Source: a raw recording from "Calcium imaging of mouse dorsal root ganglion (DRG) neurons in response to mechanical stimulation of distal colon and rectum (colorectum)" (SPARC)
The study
The authors remove the mouse colorectum with its nerves and DRGs still attached, keep them in warm Krebs solution, and image sensory neurons while stimulating the colorectum mechanically, then chemically, to characterise its sensory neurons and locate them among ganglia.

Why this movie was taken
It is one of many recordings, not chosen for its content, and may be uneventful. It shows a T12 ganglion of mouse 20200910 (saline group; treatment not explained). The file name indicates graded distension, 15 to 60 mmHg; "Lyr2" is probably a focal layer. VGLUT2 sensory neurons express GCaMP6f (brighter when calcium rises); only a small share of a ganglion's neurons serve the colon. Left: widefield fluorescence, reduced in size. Right: the same field, aligned, showing each spot's rise over baseline relative to its surroundings (black none, white 5%), lightly smoothed. It hides whole-field changes; focus shifts, movement or debris can light it up, and rings or crescents during shifts are probably dust. One frame in 2 of 211 was kept (106), so brief events can be missed. Stimulus times, frame times and scale are unknown; complete recordings in this series last about 30 to 35 s.

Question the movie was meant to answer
Does any neuron in this ganglion change its calcium signal during colorectal distension, and if so, where and when?

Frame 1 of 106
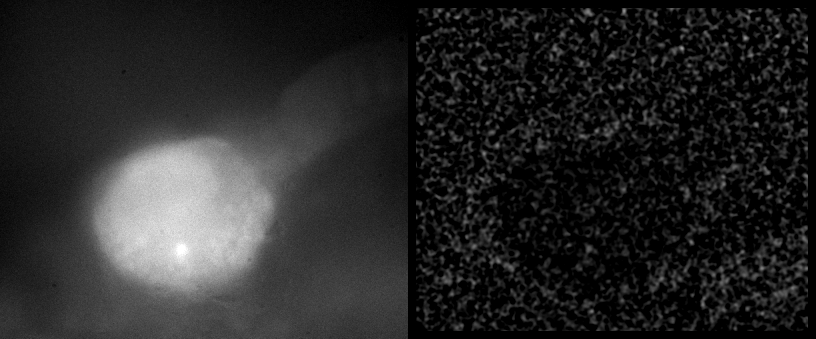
The T12 ganglion houses the cell bodies of sensory neurons whose axons run out to the periphery and centrally to the spinal cord, and only a few of them probably reach the colorectum. When distension stretches the gut wall, mechanically gated channels in the endings of colonic afferents depolarise them and spikes travel toward the cord. Spikes that also invade the soma open voltage-gated calcium channels there, and GCaMP6f reports the calcium entry as a quick rise followed by a slower decay as calcium is pumped out and buffered. Graded pressure should therefore recruit low-threshold afferents first and high-threshold ones later.

For now the packed VGLUT2 neurons give a broad resting glow, blurred by out-of-focus cells, and a fainter trunk, probably the nerve or root, leaves one side. One compact spot near the margin opposite the trunk is much brighter than its neighbours. It is probably a single neuron with high resting calcium, because of injury or ongoing firing, or with strong GCaMP expression; brightness alone cannot separate these, and its centre is at the top of the display range. On the rise map this cell already stands about 1% above its baseline, the strongest soma-sized patch in the ganglion, though only just clear of an unusually noisy first frame. One frame cannot show whether its calcium is falling from earlier activity or the tissue is slightly off its usual position. No other neuron stands out.

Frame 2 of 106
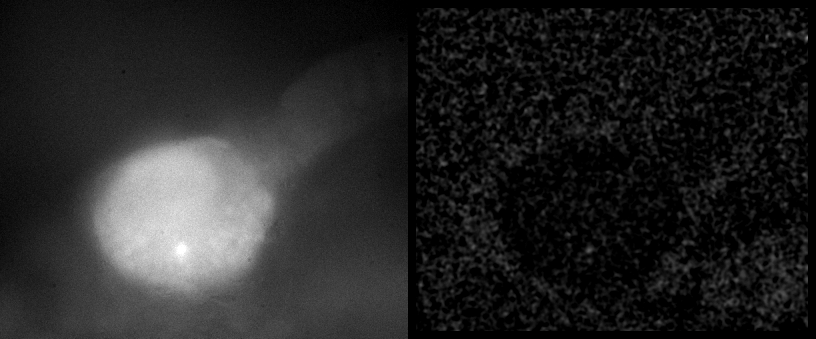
Most of the ganglion's neurons stay at rest, and no new soma-sized calcium rise appears, so there is no sign yet that colonic afferents are starting to load their cell bodies with calcium. The resting GCaMP6f glow keeps the same pattern, and the fine speckle on the rise map weakens both over the ganglion and outside it, which points to measurement noise and not to neurons quieting together.

The bright marginal neuron is the exception: its patch on the map, about 0.8% above baseline, stays in place and is the strongest over the packed somata, though weaker than in the frame before. A cell whose calcium is settling after earlier firing would look like this, but so would bleaching of a strongly labelled cell or a slight shift of the ganglion, so I would not call it a response to distension. A broad haze in the background, around the ganglion and beyond its flank, lies where no cell bodies are packed and is more likely fading out-of-focus light. Either the gut is not yet distended, or the pressure has not recruited a neuron visible in this focal layer; the frames cannot say which.

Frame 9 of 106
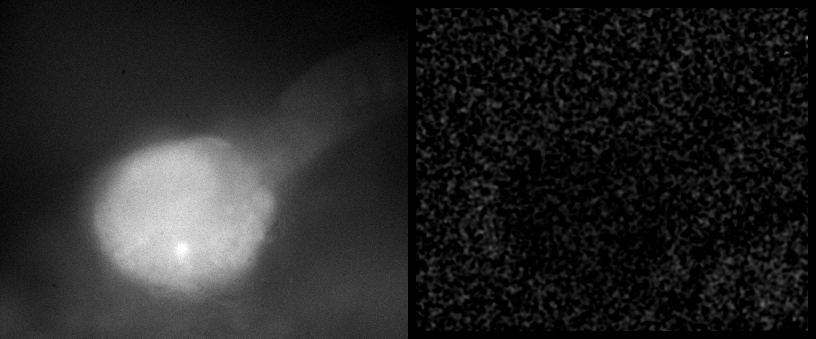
The bright marginal neuron loses its small excess over this interval, sinking smoothly from about 0.7% to 0.2% above baseline, while no other cell body lifts its GCaMP6f signal out of the flicker. A slow fall without a preceding rise could be calcium clearing after earlier activity. The ganglion also shifts by a small fraction of a soma's width around frame 6, however, and the indicator bleaches fastest at the start of illumination, so the cause stays open. Nothing here looks like an afferent being recruited by distension.

A weak band on the rise map that first follows the ganglion's edge fades as well, together with a broader haze in the background beyond its flank. Firing neurons should light up as separate somata, so these more likely reflect out-of-focus light bleaching or the tissue settling. The speckle is also weaker over the ganglion than around it, probably because brighter tissue has proportionally less photon noise, and does not mean that its neurons are being inhibited.

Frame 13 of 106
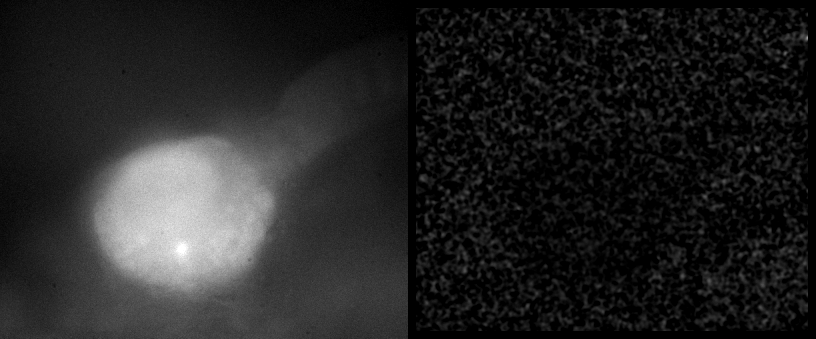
The ganglion's neurons stay at rest through this interval. None of the cell bodies visible in this focal layer shows a GCaMP6f rise that lasts from frame to frame, so no colonic afferent is detectably loading its soma with calcium. The strongest speck on the rise map lies just outside the ganglion, where no cell bodies are evident, and is gone by the next frame. In DRG somata, the calcium left by a burst of spikes usually takes longer to clear than it took to build up, so a real response should be soma-sized and fade over several frames.

The bright marginal neuron also holds steady, with no added rise, and the faint haze along the ganglion's edge opposite the trunk weakens further, which fits the tissue or focus settling. This silence cannot distinguish an undistended gut from afferents below threshold, or from spikes too sparse to detect.

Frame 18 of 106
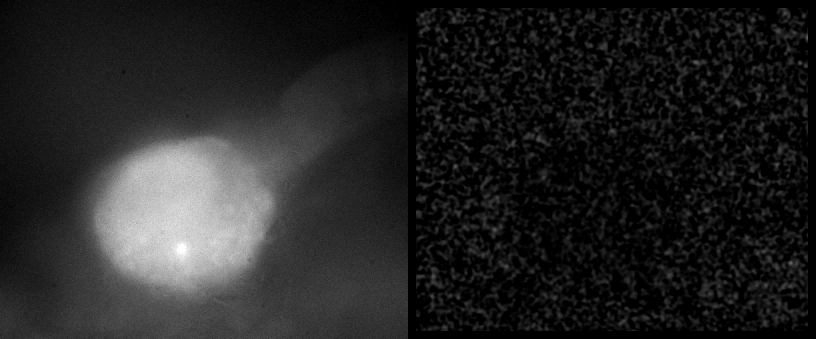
The ganglion's neurons remain at rest: no cell body shows a soma-sized GCaMP6f rise that builds and then decays over successive frames, and the bright marginal neuron adds nothing clear to its already high signal. The strongest local rise lies just outside the flank away from the trunk. It gathers from frame 15, reaches nearly 0.9% at frame 17 and is only slightly weaker in the current frame. That time course could pass for calcium entry, but it sits beyond the packed somata, within a weak haze along that flank, so slight tissue movement, defocus or drifting debris is likelier than firing. A fainter patch just inside the same flank appears in the last two frames, barely above the flicker, and only further persistence would make it a candidate neuron.

Continued quiet is compatible with sparse colonic innervation: even if the gut were already distended, most T12 neurons probably serve other targets and would have no reason to fire. A few isolated spikes in a colonic afferent could also load too little calcium to show through the out-of-focus glow.

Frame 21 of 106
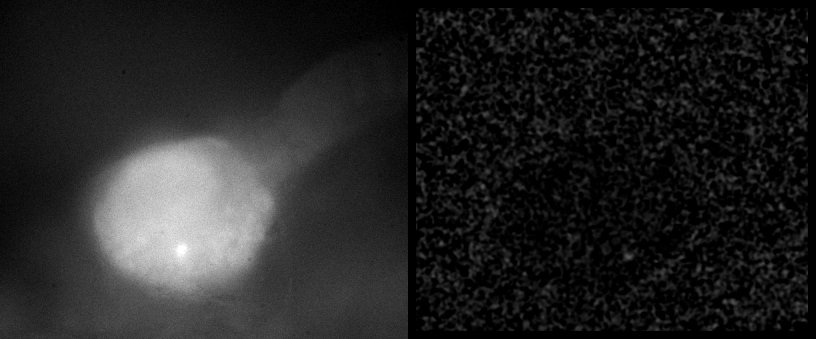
One neuron in the ganglion may now be starting to take up calcium. A compact patch of rise appears within the packed somata, about midway between the bright marginal neuron and the nearby flank. It is absent in frame 19, then holds the same place in frames 20 and 21, climbing from about 1.5% to 2% above its immediate surroundings, and it is slightly smaller than the bright cell. Persistence, size and position make it the first credible candidate, and it is the strongest rise over the packed somata away from the bright cell since the first, unsettled frames. If real, it probably reflects spikes invading the soma and opening calcium channels, with GCaMP6f holding the signal between frames.

The rise is small, and a fainter speck outside the ganglion also persists. The ganglion shifts by a small fraction of a soma's width just beforehand, which could mimic a response, but it held a similar position at the start of the recording without this patch. A slow decay would support firing. Without stimulus times, it cannot be tied to distension.

The bright marginal neuron stays steady, and the patches noted earlier at the opposite flank have faded.

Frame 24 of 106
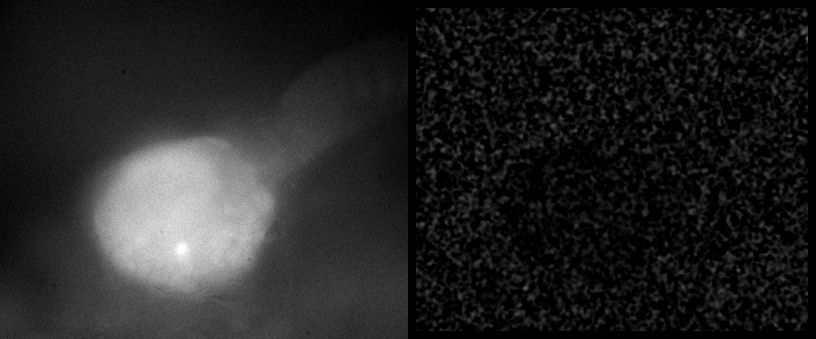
The candidate neuron's calcium signal now decays, which makes it more like a brief response than it was at its first appearance. From its peak of about 2% above its surroundings at frame 21, the patch between the bright marginal neuron and the nearby flank falls to about half in frame 22, is near the flicker in frame 23 and is gone in the current frame. A quick onset and a fall over two or three frames is what GCaMP6f should report after one or a few spikes. In lumbosacral DRG neurons it resolves single spikes at up to 4 Hz, so small transients can clear within a fraction of a second [PMC6513768]. If this is a complete recording of about 30 to 35 s, the kept frames are roughly 0.3 s apart and the event lasts about a second.

The ganglion shifts back slightly at the current frame, but the signal has fallen before that, so movement explains it poorly. It remains one small event close to the noise, and chance is not excluded. It was not the sustained discharge expected from a slowly adapting afferent held under distension. The other visible somata, including the bright marginal neuron, show no lasting rise.

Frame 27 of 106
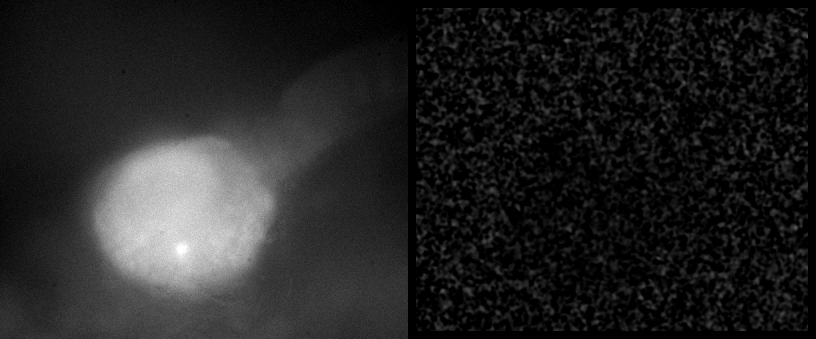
The ganglion's neurons stay at rest: no soma-sized GCaMP6f rise builds or persists, and the candidate between the bright marginal neuron and the nearby flank does not fire again. The lack of a return rules out a sustained afferent discharge in that cell, but fits a short burst as well as it fits chance. The bright marginal neuron also adds nothing to its high resting signal.

A tiny speck of rise appears on the ganglion's flank and holds for two frames before it weakens. It is much smaller than the bright cell, lies where a small dark spot sits in the fluorescence, and appears just after the ganglion shifts slightly, so dust or tissue movement is likelier than calcium entry into a neuron. If the gut is already distended, either no colonic afferent in this focal layer is firing steadily, or its spikes are too sparse to load the soma detectably.

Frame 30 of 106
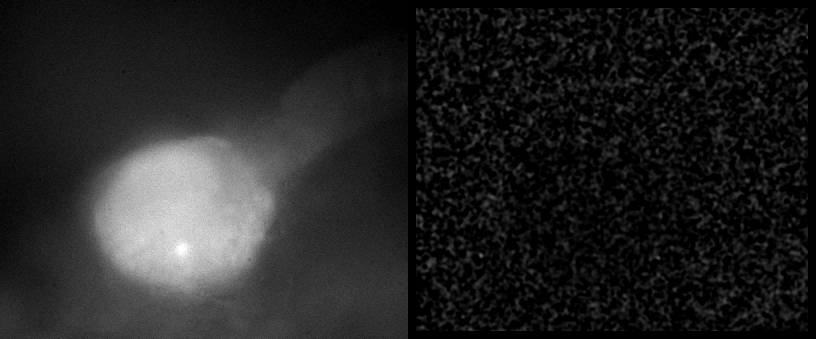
The ganglion's neurons stay at rest: no cell body shows a GCaMP6f rise that builds and carries over from frame to frame, and the bright marginal neuron adds nothing to its steady signal. The strongest specks are tiny. One lies outside the ganglion, beyond the packed somata. Another, in the latest frame only, sits on the flank near the small dark spot where a speck was noted before. Its return at that spot fits dust or slight tissue movement better than a neuron, which should light up across a whole soma and fade gradually.

The continued quiet argues against strong, sustained firing in the neurons resolved here. It says little about deeper somata, whose small calcium rises would be diluted by the out-of-focus glow, or about whether the colorectum is yet under pressure.

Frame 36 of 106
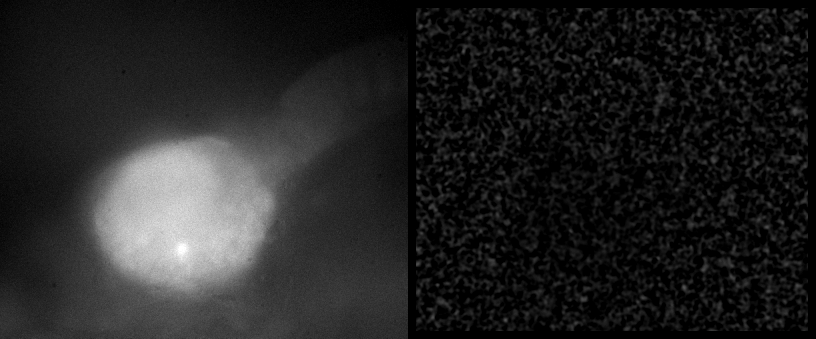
The ganglion's neurons stay at rest: no soma-sized GCaMP6f rise builds or carries over between frames, and the bright marginal neuron adds nothing to its steady signal. The tiny speck at the flank's dark spot does persist, at a nearly constant level, through the whole interval. It neither peaks nor decays as calcium in a soma should, and the ganglion sits slightly off its average position all this time, so a fixed dust spot offset against shifted tissue explains it best.

The only other hint of structure on the rise map is a very faint arc in the last frames. It lies in the background between the ganglion and the trunk's outer edge, where no cell bodies are evident. Calcium entering a soma should fill a compact patch, and spikes travelling along axons should follow the trunk, so a thin curve beside both is more likely dust displaced by the same slight shift. It is barely above the flicker and could itself be chance.

About a third of the kept recording has now passed without a sustained response in this focal layer. That fits an undistended gut or, equally, a layer with few or no colonic afferents.

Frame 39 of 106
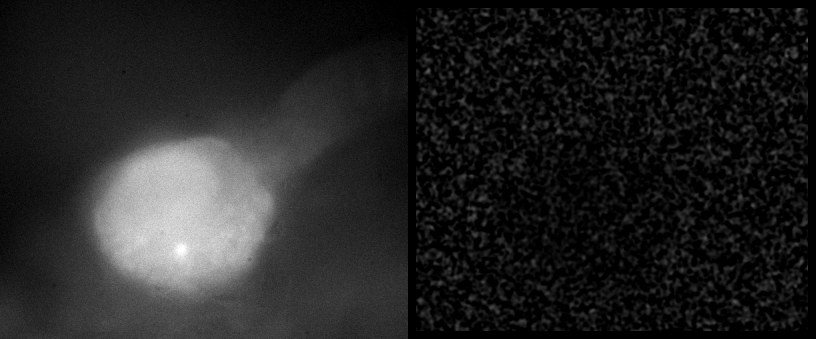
The ganglion's neurons stay at rest: no soma-sized GCaMP6f rise appears over the packed cell bodies or carries from one frame to the next, and the bright marginal neuron again adds nothing to its steady signal. The faint arc beside the trunk does not persist, so chance flicker now explains it at least as well as dust.

The trunk shows no lasting rise either, but that is weak evidence about traffic in its axons. A spike lets little calcium into a thin axon, and signal from a few colonic fibres would be spread among many others, so afferents could be conducting unseen. What this interval argues against is narrower: a resolved neuron firing hard enough to keep its soma loaded with calcium.

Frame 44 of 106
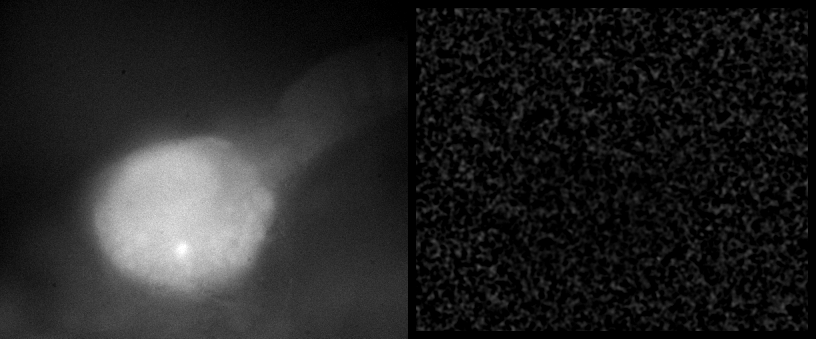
The ganglion's neurons stay at rest. No cell body shows a GCaMP6f rise that builds and then decays, and the bright marginal neuron holds steady. The flicker on the rise map rearranges from frame to frame, apart from faint returns at the flank's dark spot and at the margin opposite the bright neuron, both of which begin as the ganglion shifts slightly at frame 43.

The rise map would hide a calcium change shared by the whole ganglion, but in the direct fluorescence the resting glow has only sunk slowly, by about 2% since the start, as expected from bleaching, so there is no sign of a common rise. That is the expected background for distension, which should excite scattered colonic afferents and not the population together. In other work, splanchnic muscular afferents adapt faster to maintained distension than pelvic ones, and mesenteric afferents are often rapidly adapting [PMC6288476], so a thoracolumbar afferent may fire mainly as the wall is stretched. Such a short burst could leave little trace between kept frames. A slowly adapting afferent discharging strongly in this layer should have been visible, and none is.

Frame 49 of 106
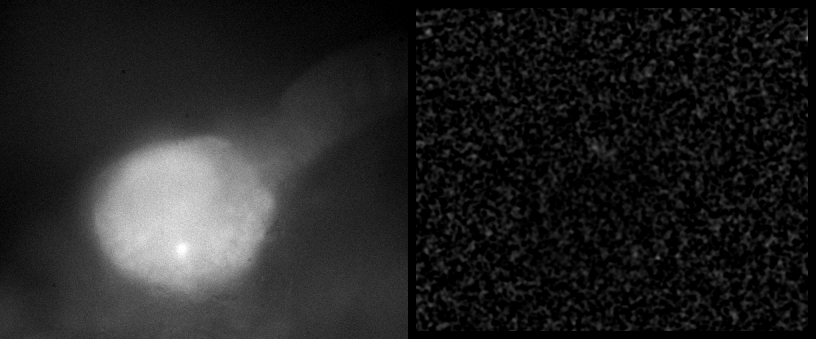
A neuron near the earlier candidate may have fired briefly. At frame 48 a compact, soma-sized patch of rise appears between the bright marginal neuron and the flank's dark spot, about half a soma's width from the place that rose at frames 20 to 22. It stands nearly 3% above its surroundings, then falls to about 0.5% in the current frame. The two events are equally strong on the rise map and stronger than anything else so far over the packed somata away from the bright cell and the unsettled first frames. They could come from one deep neuron blurred differently, or from two neighbours. The tissue is not moving when it appears, so a single spike or short burst loading GCaMP6f is plausible, although one strong frame could still be chance.

A second, more diffuse patch gathers just inside the ganglion's margin, across from the bright marginal neuron. It has grown since about frame 44, right after the ganglion shifted slightly, and the speck at the flank's dark spot returned at the same time. It lies where the glow falls off steeply and is drawn out along the edge, so movement explains it better than calcium entry. The bright marginal neuron adds no rise.

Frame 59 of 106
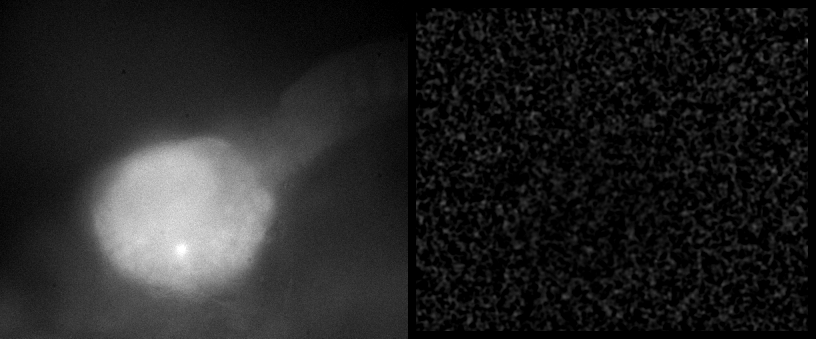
The suspected neuron at the margin does not develop a clear calcium response. Its patch of rise weakens without quite disappearing, strengthens again around frames 56 and 57, first drawn out along the ganglion's edge and then more compact, and sinks toward the flicker by the current frame. It never climbs and then decays alone, as GCaMP6f should after a strong burst in one cell.

The flank speck at the dark spot follows a similar course: it stays raised, is strong again at frame 55 and fades by frames 58 and 59. Both fade as the ganglion drifts back by less than a tenth of a soma's width, so slight tissue movement across a steep edge is now the better explanation for the margin patch, though sparse spikes in one out-of-focus neuron remain possible.

The place between the bright marginal neuron and that flank does not light up again, so its earlier rise at frame 48 was brief. The bright marginal neuron itself shows a slight excess of about 0.5% in the last two frames, as the tissue shifts, and no sustained afferent discharge is evident.

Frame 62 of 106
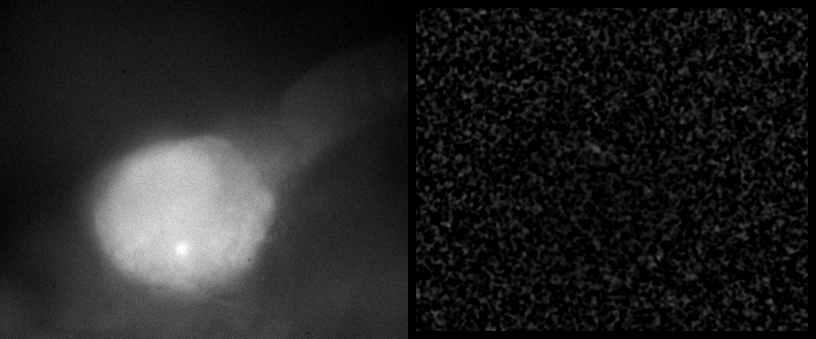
The suspected margin neuron, across the packed somata from the bright marginal cell, lights up again, but probably because the tissue moved. After being weak in frames 59 to 61, a small, slightly drawn-out patch of rise appears in the current frame just inside that edge, at or very near the place where it came and went before.

Two explanations remain. Sparse spikes or short bursts in one afferent could each add a little calcium that is cleared before the next, so GCaMP6f never builds to a sustained signal. Alternatively, slight tissue movement, perhaps passed along from the attached gut, could repeatedly brighten this steep edge. The second is favoured: between frames 60 and 62 the ganglion jumps by nearly a tenth of a soma's width, and the flank speck at the dark spot brightens in the same frame as the margin patch. One frame cannot show a rise and decay, so this is not a response. The bright marginal neuron and the other resolved somata add no rise.

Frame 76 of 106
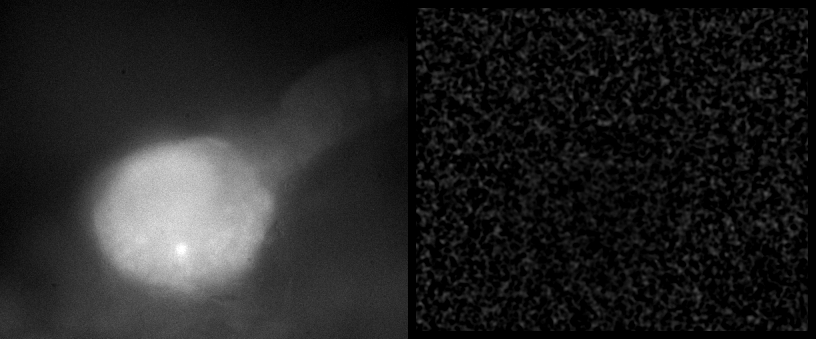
The suspected margin neuron again fails to build a calcium response. Its patch of rise is as strong at frame 63 as before, drops to about half by frame 64, lingers faintly to frame 75 and is gone in the current frame. The speck at the flank's dark spot also stays raised until about frame 74 and is then lost. Both go as the ganglion moves back between frames 72 and 76, which favours tissue movement, so I would not count the margin cell as a responder.

A faint, soma-sized patch joins the flank speck around frames 69 to 71, on its inner side. It grows while the tissue is still, so the shift does not readily explain it, and it lies one to two soma widths from the places that rose at frames 20 to 22 and at frame 48. In another focal layer of this same ganglion, a neuron overlapping this position gives a clear response during distension, so this could be its out-of-focus trace. It is weak in the direct fluorescence, though, and other parts of the nearby edge brighten too.

The bright marginal neuron and the other resolved somata add no lasting rise, leaving no evidence of strong, sustained afferent discharge in this focal layer.

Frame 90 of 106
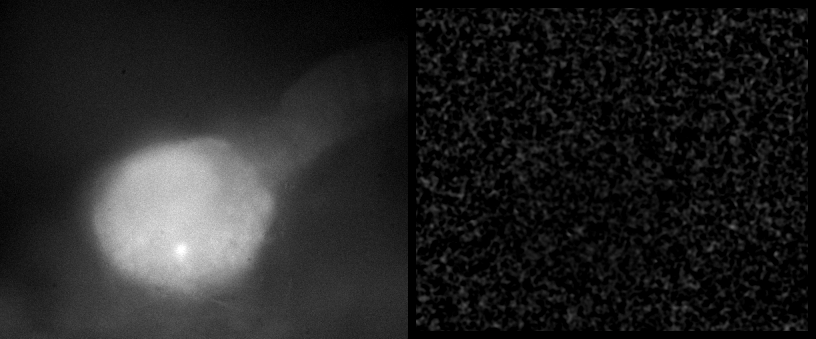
The ganglion's neurons remain at rest. No cell body shows a clear GCaMP6f transient, and the suspected margin neuron stays near the flicker now that the ganglion has settled in a slightly different position. The bright marginal neuron shows only a weak, fluctuating excess of about half a percent, and a low haze appears along the edge away from the trunk; both arrive with that shift, so neither reads as firing. A thin, angular streak in the current frame lies out in the background, away from the packed somata, and may be chance flicker.

About 85% of the kept recording has now passed. If the pressure steps run upward through it, the stronger ones have probably begun, and high-threshold afferents should be firing if this layer holds any. Their sparsity would not be surprising at T12: in other work on mouse colon, stretch-sensitive muscular afferents make up about 10% of mechanosensitive afferents in the splanchnic pathway, whose somata lie in thoracolumbar ganglia, against about 21% in the pelvic pathway [PMC6288476]. Without pressure times, an undistended gut is still possible.

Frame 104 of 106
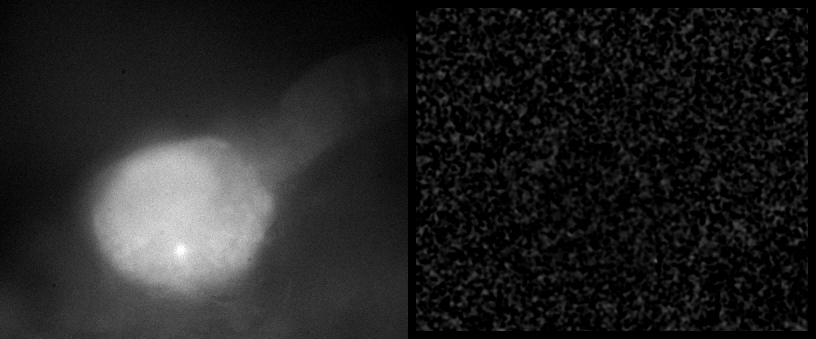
The ganglion's neurons approach the end of the recording without a clear calcium response in this interval. The suspected margin neuron shows one weak return at frames 91 and 92 and is then at the flicker level. A very faint haze of rise lies elsewhere, as an uneven band just inside the ganglion's shoulder on the side away from the trunk, with a short oblique streak on the trunk side at frames 97 and 98. One soma loaded by spikes should keep a compact outline, so uneven bands along steep edges fit slight movement or defocus better than firing, and the ganglion is slowly drifting over these frames.

The tiny flank speck is also back in the current frame, but now on the opposite side of the dark spot. A fixed dust spot should give exactly that when the tissue moves the other way, which makes calcium entry there very unlikely.

The bright marginal neuron keeps only a slight excess of about half a percent that goes with the shift, so its high signal stays a resting property. No neuron discharges strongly and steadily here, which does not show that T12 lacks colonic afferents.

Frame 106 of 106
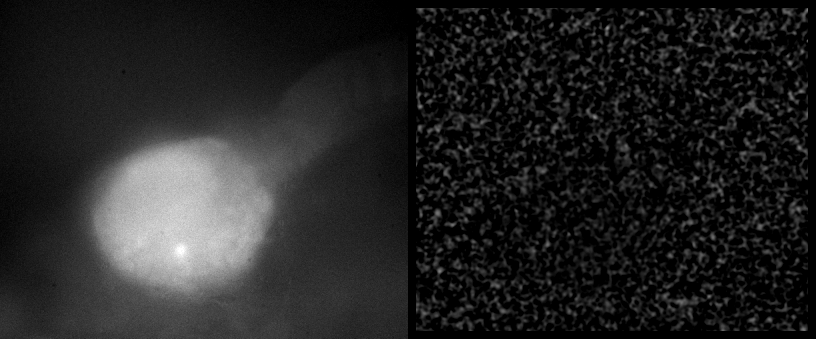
The ganglion's neurons end the recording without a new calcium response. The suspected margin neuron stays at the flicker level, and the faint haze on the neighbouring shoulder holds for one more frame without climbing, then weakens in the last. The flank speck also carries over once before being lost, and the ganglion is still drifting slightly, so movement remains likelier than firing for both. A small patch at the ganglion's edge near the trunk appears only in the last frame, with nothing afterwards to test it. The flicker is stronger there across the whole field, background included, probably because less smoothing is possible at the end of the record, so it is not neurons firing together.

The bright marginal neuron again adds no clear rise. For this focal layer, then, no resolved soma showed strong, sustained calcium entry, and the brief rises between that cell and the flank remain the only credible candidates. Colonic afferents may be few here, too deep, below threshold or firing too briefly; without pressure times, these cannot be separated.

